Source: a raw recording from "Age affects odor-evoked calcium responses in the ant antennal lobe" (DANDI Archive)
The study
The authors image calcium in the antennal lobe of living clonal raider ants (Ooceraea biroi) given general odorants or alarm pheromones, and ask whether odour coding differs between young, nurse-like ants (about two weeks old) and older, forager-like ants (about two months old).

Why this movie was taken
It is one recording of many, across ages, odours and two concentrations; nobody chose it for what it shows, and it may be uneventful. A 20-day-old worker (young group) received 48% ethylpyrazine, a general odorant, triggered from 2.4 to 7.4 s. GCaMP6s, in Orco-positive olfactory sensory neurons, reports calcium in their axons in the glomeruli. Two-photon, right antennal lobe; up is lateral, right anterior, though the picture may be rotated or mirrored. Top row: mean of 4 planes 25-70 µm deep; bottom row: mean of 4 planes 85-130 µm deep; glomeruli outside these are missed. Left: fluorescence. Right: dF/F against the first 3 volumes (dark grey none, brighter a rise, black a fall). 40 frames, 1.21 s apart, 0 to 47.18 s; 0.385 µm per pixel. Aligned in x and y only: depth shifts can cause flicker or mottling, and bleaching slow dimming.

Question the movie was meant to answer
Does calcium in the glomeruli change around the odour, and if so where, when and for how long?

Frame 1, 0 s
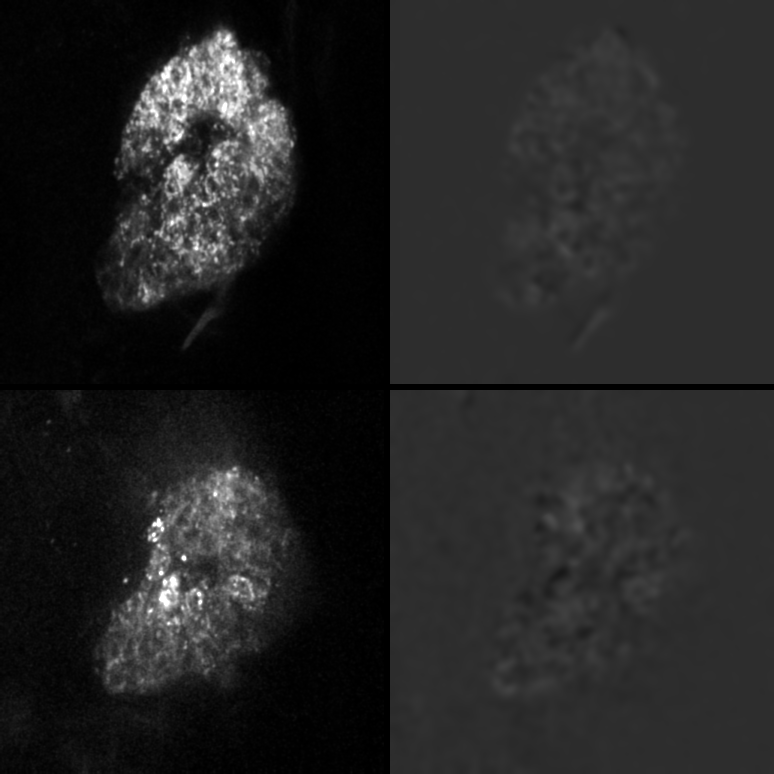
The axon terminals of Orco-positive olfactory sensory neurons are at rest here, before the odour. Their cell bodies lie in the antenna, where odorants gate receptor-Orco cation channels. Spikes then travel to the antennal lobe, open voltage-gated calcium channels in the terminals and drive transmitter release onto projection and local neurons. GCaMP6s therefore reports this input stage, not the lobe's output. In insects, axons sharing a receptor generally converge on one glomerulus, and clonal raider ants have about 500, so an odour can be read as a pattern of active glomeruli.

The shallow planes show densely packed, granular terminal neuropil around a dim core that probably holds few sensory axons. The deeper planes are fainter, with a few bright, ring-like glomeruli near the core, consistent with sensory axons ending mainly in the glomerular rim. Their brightness may reflect more reporter or more axons as well as resting calcium.

No glomerulus stands out in dF/F; the weak mottling follows fine texture, as noise or slight movement would. Because this volume is part of the baseline, that flatness is partly built in. Ethylpyrazine, triggered at 2.4 s, will test which glomeruli in this young worker take up calcium, and for how long.

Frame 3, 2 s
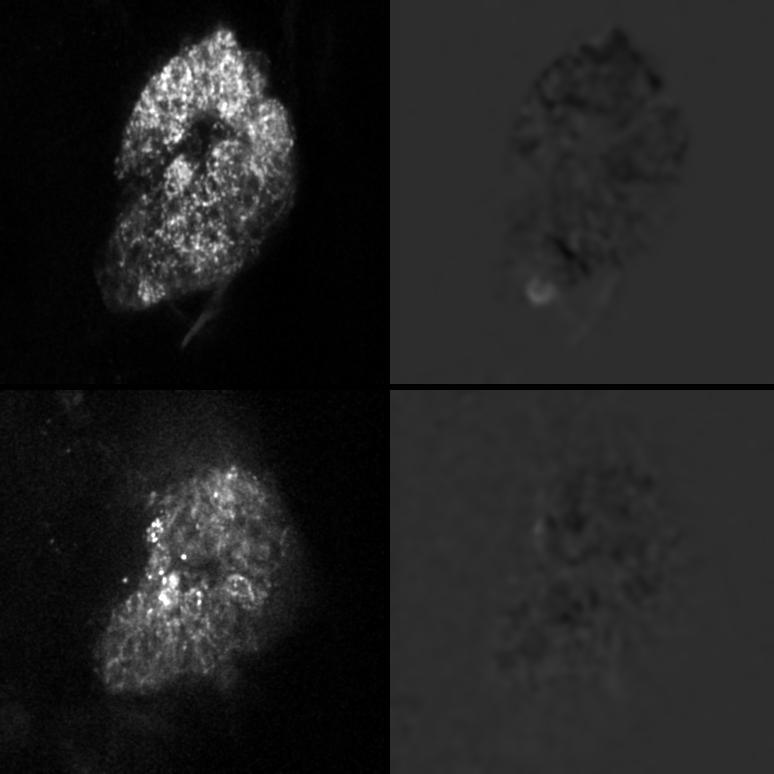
The sensory axon terminals of one small glomerulus, at the edge of the shallow lobe near the thin fibre-like strand, seem to change their calcium on their own. Their GCaMP6s signal dips at 1 s, before the odour, then rises above its starting level now as a partial ring, which fits terminals concentrated at the rim. The dip looks deeper because this bright volume is in the baseline, but the resting fluorescence falls and recovers too.

In other insects, Orco neurons fire without odour, and a bout shared by axons of one receptor type would raise just one glomerulus. That is probably the cause here, though tissue shifting in depth could contribute: a fine process has also come into view beside the strand. The valve has only just been triggered, so an odour response is unlikely.

The remaining terminals show only faint, diffuse dimming, suggesting slight bleaching or movement; no deep glomerulus is recruited.

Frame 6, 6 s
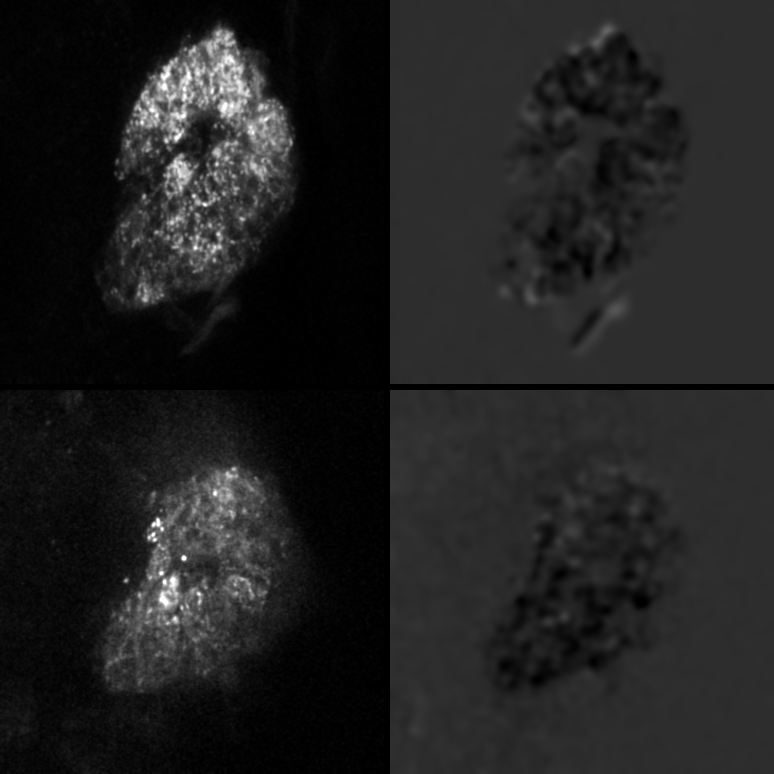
No glomerulus shows a convincing odour response yet, although the valve has been open for more than 3 s. A receptor type driven by ethylpyrazine should load its axon terminals with calcium and brighten one whole glomerulus for several volumes, and none does so at either depth. The odour may still be on its way, too few spikes may be reaching these terminals, or the responding glomeruli may lie outside the planes.

The small glomerulus at the lobe edge keeps fluctuating: its rim is faintly raised at 4 s, the glomerulus falls sharply at 5 s, and it partly recovers now. Its deepest fall comes when the rest of the lobe is relatively steady, which favours bursts and pauses in ongoing firing over movement alone.

The wider, mottled darkening now is probably tissue movement plus some bleaching, because the nearby strand shifts too, leaving paired dark and bright edges. Inhibition of the terminals by local neurons could also lower calcium, but nothing here singles it out.

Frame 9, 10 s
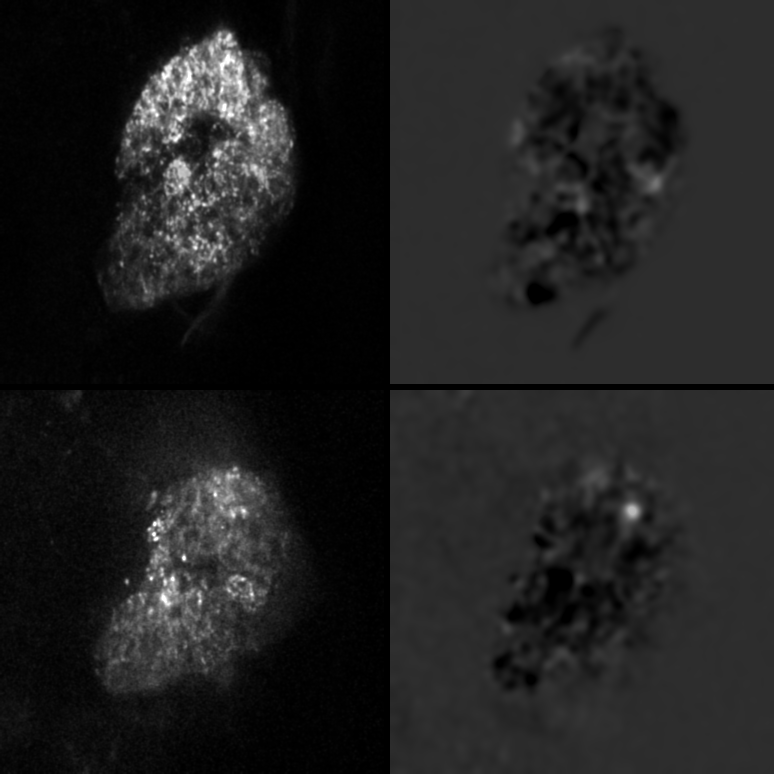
Axon terminals in one small deep glomerulus, near the end of the lobe farthest from the strand, are probably taking up calcium in response to the odour. Their GCaMP6s signal is about 13% above its start at 7 s, 50% at 8 s and 65% now, brightest in puncta. A compact, growing rise fits convergent axons of one receptor type being driven together. It begins almost 5 s after the valve was triggered, so odour probably reached the antenna late or built up slowly, with GCaMP6s adding lag. In a second ethylpyrazine recording from this ant, terminals at the same place also begin to rise at about 7 s; with alarm pheromone they do not.

Two weaker rises join it: a patch of terminals at the shallow lobe's edge, about 12% up at 8 s and 21% now, and a neighbouring deep glomerulus, about 20% up now. The tissue shifts in depth now, as the strand thins and the bright cluster beside the core dims, but the main rise and the patch had already begun.

The small lobe-edge glomerulus falls sharply at 8 s, before this shift, and stays low. Its axons may be quieter, though part of it may also have left the planes.

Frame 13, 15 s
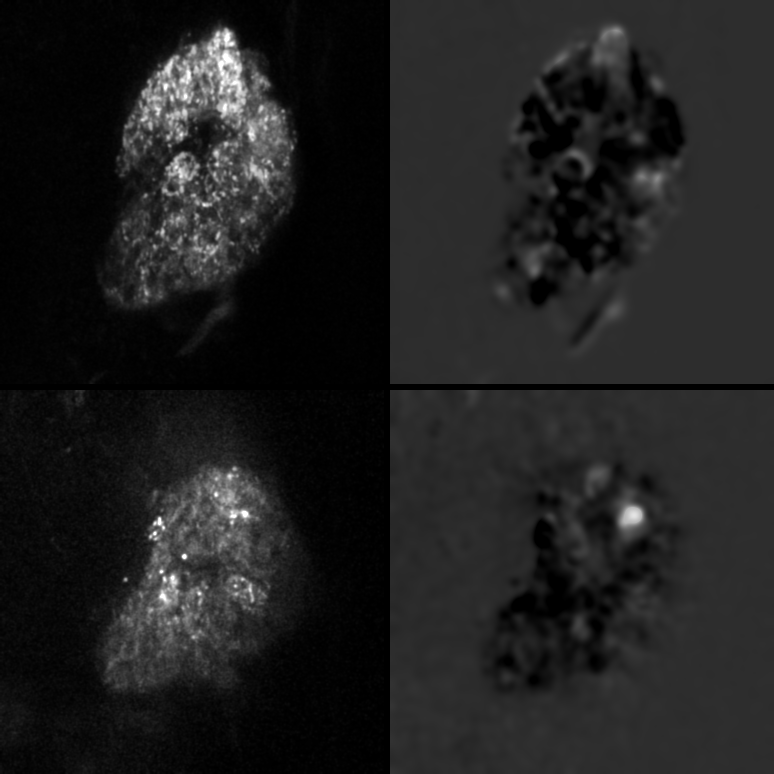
The axon terminals of the small deep glomerulus now hold a sustained calcium load. Their GCaMP6s signal is about twice its starting level from 11 to 13 s, while the strand returns close to its starting look, and about 150% above it now, so the brief shift at 10 s cannot explain it. The neighbouring deep glomerulus peaks at 12-13 s, more than 40% up, and the patch at the shallow lobe's edge reaches about 30% now. Growth after the valve closed at 7.4 s implies lingering odour, prolonged firing or slow calcium clearance. In this ant's second ethylpyrazine recording the same three places are also still high at this time, which makes gradual depth drift an unlikely common cause.

The tissue does shift again now: the shallow glomerulus beside the core changes from a filled cluster to rings, a different optical section through its rim terminals. The widespread darkening and the new rise at the lobe tip are therefore suspect.

The small lobe-edge glomerulus stays about 25-35% below its start, with only a slight lift at 12 s. Its earlier swings between full brightness and dimness have given way to a lasting low state.

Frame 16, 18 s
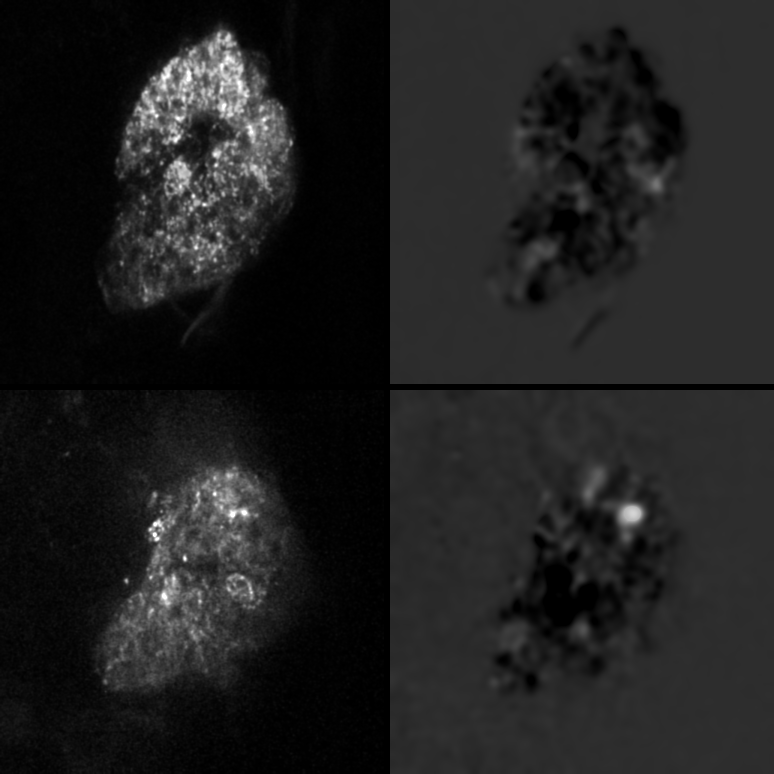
The axon terminals of the small deep glomerulus seem to have reached a plateau: their GCaMP6s signal stays strong from 15 to 18 s, with no clear decay more than 10 s after the valve closed. GCaMP6s usually decays within a few seconds, so the reporter alone would not hold this signal; lingering odour or continued firing could. The persistent bright puncta would also fit a lasting depth offset, so this is still a probable response, not a proven one. The weaker neighbouring deep glomerulus and the shallow lobe-edge patch remain raised, without spreading.

The rise at the lobe tip is gone by 16 s as the shallow glomerulus beside the core regains its filled look, so it was tissue movement. The deep ring's sharper outline and the core's darkening at 18 s probably are too.

The small lobe-edge glomerulus is deeply low at 16 s, when the strand is nearest its starting look, and partly recovers at 17 s. That again favours pauses in spontaneous firing.

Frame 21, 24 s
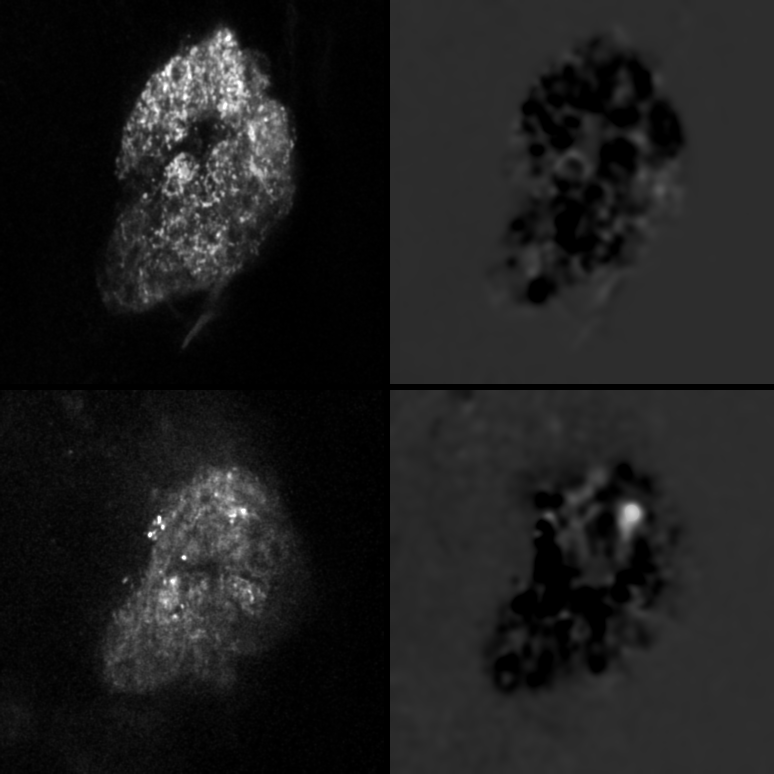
The axon terminals of the small deep glomerulus stay loaded with calcium nearly 17 s after the valve closed: their GCaMP6s signal varies between about 115% and 150% above its start with no clear decay. Repeated tissue shifts fail to abolish it. A load this long needs continued firing, lingering odour or slow clearance. In flies, some odorants leave a receptor neuron firing for minutes after a half-second pulse (PMC4735300), and sensory axons in the antennal lobe can keep raised calcium after odour offset (PMC5960692), so a long plateau does not argue against a real response. The faint tail beside it at 22-24 s is not secure recruitment of another glomerulus.

The two weaker responders are now declining. The neighbouring deep glomerulus falls from about a third above its start to about 15%, with a brief return at 23 s, and the shallow lobe-edge patch to only a few percent. Recovery at different rates suggests that receptor types differ in how long they stay driven. The tissue shifts at 24 s, turning the deep ring into a filled cluster and darkening both depths; that is movement added to bleaching, rather than identifiable inhibition.

The small lobe-edge glomerulus stays 35-50% below its start while the strand shifts repeatedly, either quiet axons or gradual drift.

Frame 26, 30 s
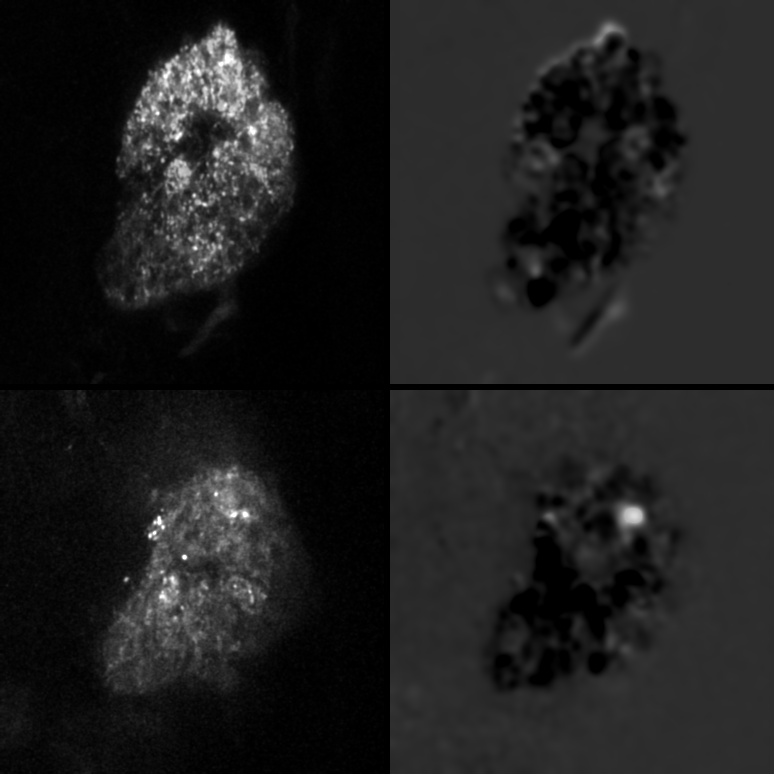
The axon terminals of the small deep glomerulus still hold their high calcium load at 30 s, almost 23 s after the valve closed, with GCaMP6s about 115-155% above its start. Its faint tail comes and goes as the strand shifts, at 24 and 28 s most clearly, so no neighbouring glomerulus is joining in. The rise is strongest in two sharp puncta but extends a few micrometres around them, where the neuropil is about 40% brighter than before the odour. Densely labelled axon swellings within a loaded terminal field would look like this, and the signal's gradual growth after the odour fits calcium better than a structure drifting into the planes. The neighbouring deep glomerulus has sunk to about 10% above its start.

The broad darkening eases in both depths around 27 s and returns by 30 s. Bleaching cannot reverse like this, and the renewed bright rim at the shallow lobe tip points to movement rather than a lobe-wide change in input.

The small lobe-edge glomerulus stays low throughout, even when the strand looks sharp at 24 and 28 s. Either its axons have gone quiet or it has partly left the planes.

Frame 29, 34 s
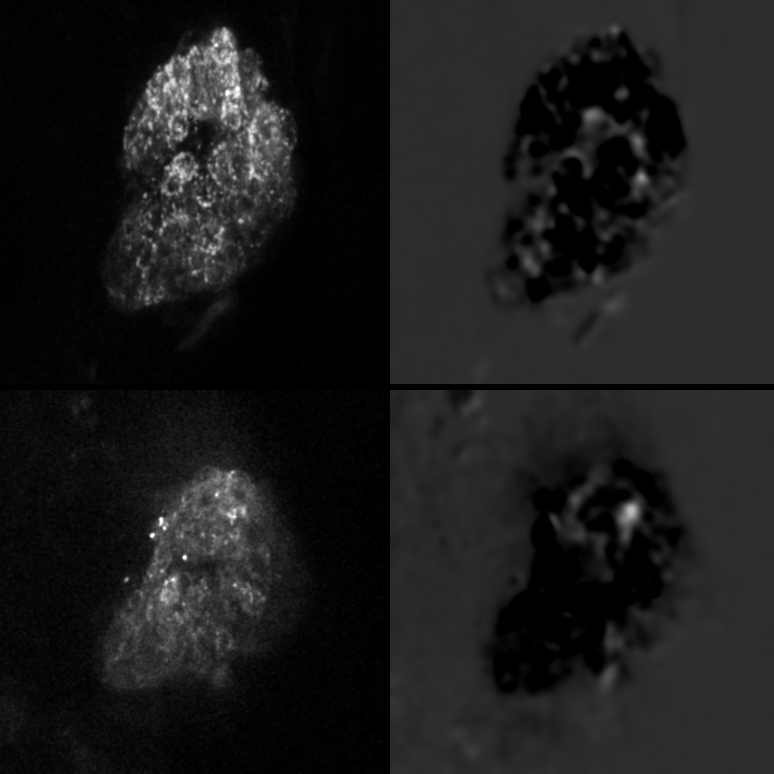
The sensory axon terminals of the small deep glomerulus keep their high GCaMP6s signal through 33 s, about 120% above its start and 25 s after the valve closed. The strand nearly disappears from dF/F at 33 s, so the shallow tissue is probably close to its starting depth there, yet this glomerulus remains bright; that supports a lasting calcium load over a depth offset. The neighbouring deep glomerulus has returned to its starting brightness by 33 s, so its response has probably largely ended, and the shallow lobe-edge patch is back below its own start.

At 34 s the signal of the small deep glomerulus halves, but the whole lobe shifts in the same volume. The shallow terminals suddenly outline several glomeruli as rings, the deep bright cluster beside the core changes shape, and both depths darken broadly. A deeper or shallower cut through rim-concentrated terminals explains this better than calcium clearance or lobe-wide inhibition.

The lobe-edge glomerulus is still about half its starting brightness at 33 and 34 s. That it stays low when the strand looks unshifted favours quiet axons over drift, though the deeper part of the glomerulus could move separately.

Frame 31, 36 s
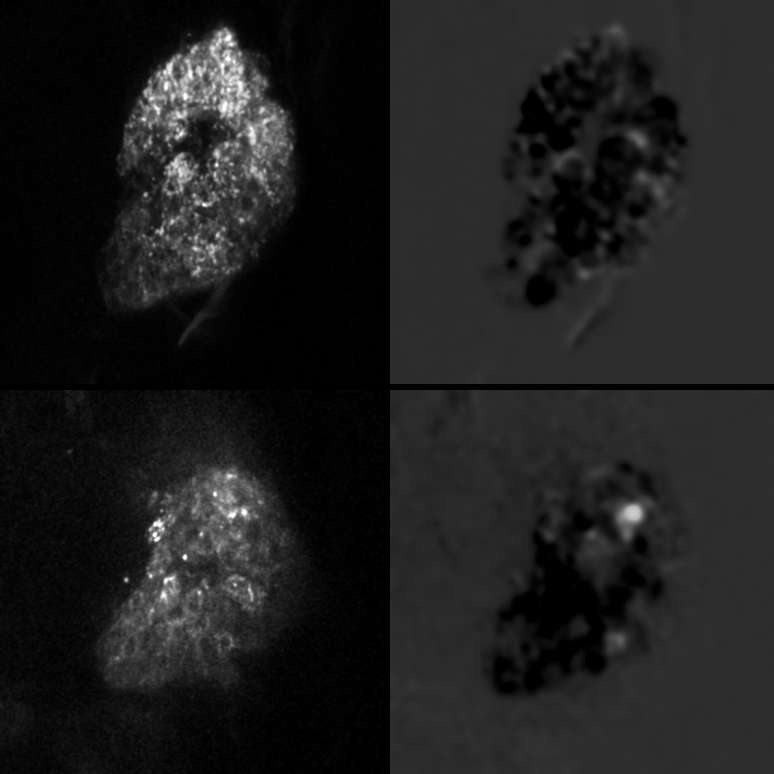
The sensory axon terminals of the small deep glomerulus regain their high GCaMP6s signal, partly at 35 s and fully by 36 s, about 115% above its start and 29 s after the valve closed. Their dip at 34 s was therefore not calcium clearance. The shallow terminals still outline glomeruli as rings at 35 s and return to dense, filled neuropil at 36 s, as the darkening eases at both depths, so tissue moving away and back explains the dip. The same sharp puncta return with the signal. Their visibility depends on depth, but they come back at the same place and nearly the same brightness, as strongly labelled axon swellings still loaded with calcium would.

The neighbouring deep glomerulus is close to its starting brightness once the tissue settles, so the prolonged load is confined to one glomerulus rather than spread across those that rose earlier.

The lobe-edge glomerulus is again a compact, deeply low disc at 36 s, about half its starting brightness, while its surroundings recover. This suggests quiet axons there, though the strand has not fully resettled. The faint deep spot on the strand-facing side shifts with the tissue, so it is not secure recruitment.

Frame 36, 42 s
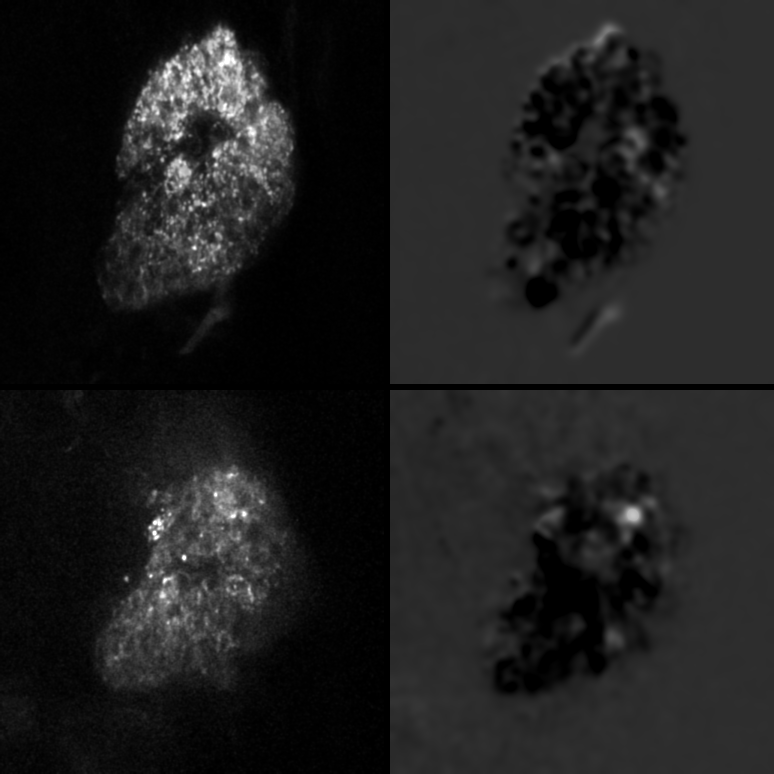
The sensory axon terminals of the small deep glomerulus are slowly unloading calcium: their GCaMP6s signal is about 105% above its start at 38-42 s, down from roughly 135% at 25-30 s, almost 35 s after the valve closed. Bleaching contributes, but the deep lobe as a whole has barely changed over that time. Its halo and tail vary as the tissue shifts, while the two sharp puncta persist. Olfactory sensory neurons usually adapt and recover within seconds of a brief pulse, but in flies some ligands outlast it by minutes at particular receptors, with similar behaviour reported for certain pyrazines (PMC4735300). Lingering ethylpyrazine or slow release from its receptor could therefore both sustain this input. In a second ethylpyrazine recording from this ant the same place is also still raised this late.

The lobe-edge glomerulus lifts partly at 38 s with a strong strand shift, then stays low from 39 to 42 s although the strand settles and shifts again. Quiet axons fit that low state best; the brief lift is probably movement.

The brighter shallow tip and the faint deep edge near the bright cluster also accompany shifts, and a smear extends beyond the deep lobe, so none shows new recruitment.

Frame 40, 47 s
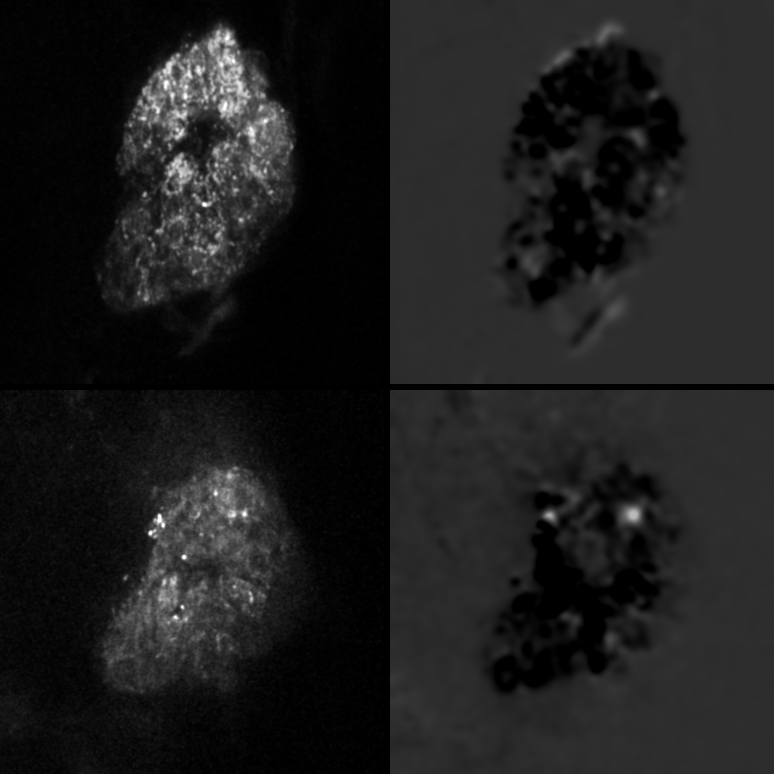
The sensory axon terminals of the small deep glomerulus have partly recovered: their GCaMP6s signal drops to about 50% above its start at 45 s, when the whole deep lobe also dims, and returns only to about 75% by the end, roughly half its plateau, almost 40 s after the valve closed. Depth movement adds to this fall, but the decline had already begun. From 44 s several sharp puncta stand out in the deep neuropil below the core, and the bright cluster beside the core narrows. These had flickered into view before, so a change of optical section explains them. The responding glomerulus behaved differently, climbing over several volumes after the odour and fading over tens of seconds.

The lobe-edge glomerulus stays about half its starting brightness even at 46 s, when the strand almost vanishes from dF/F; quiet axons remain plausible, but its dark disc is now smaller and irregular. Widespread darkening probably combines bleaching and drift.

Overall, this recording shows a probable, sparse ethylpyrazine response: one deep glomerulus rising strongly from 7-8 s and recovering slowly, with a neighbouring deep glomerulus and a shallow lobe-edge patch responding weakly and recovering by about 33 s. Weaker responses, or ones outside these planes, could have been missed.

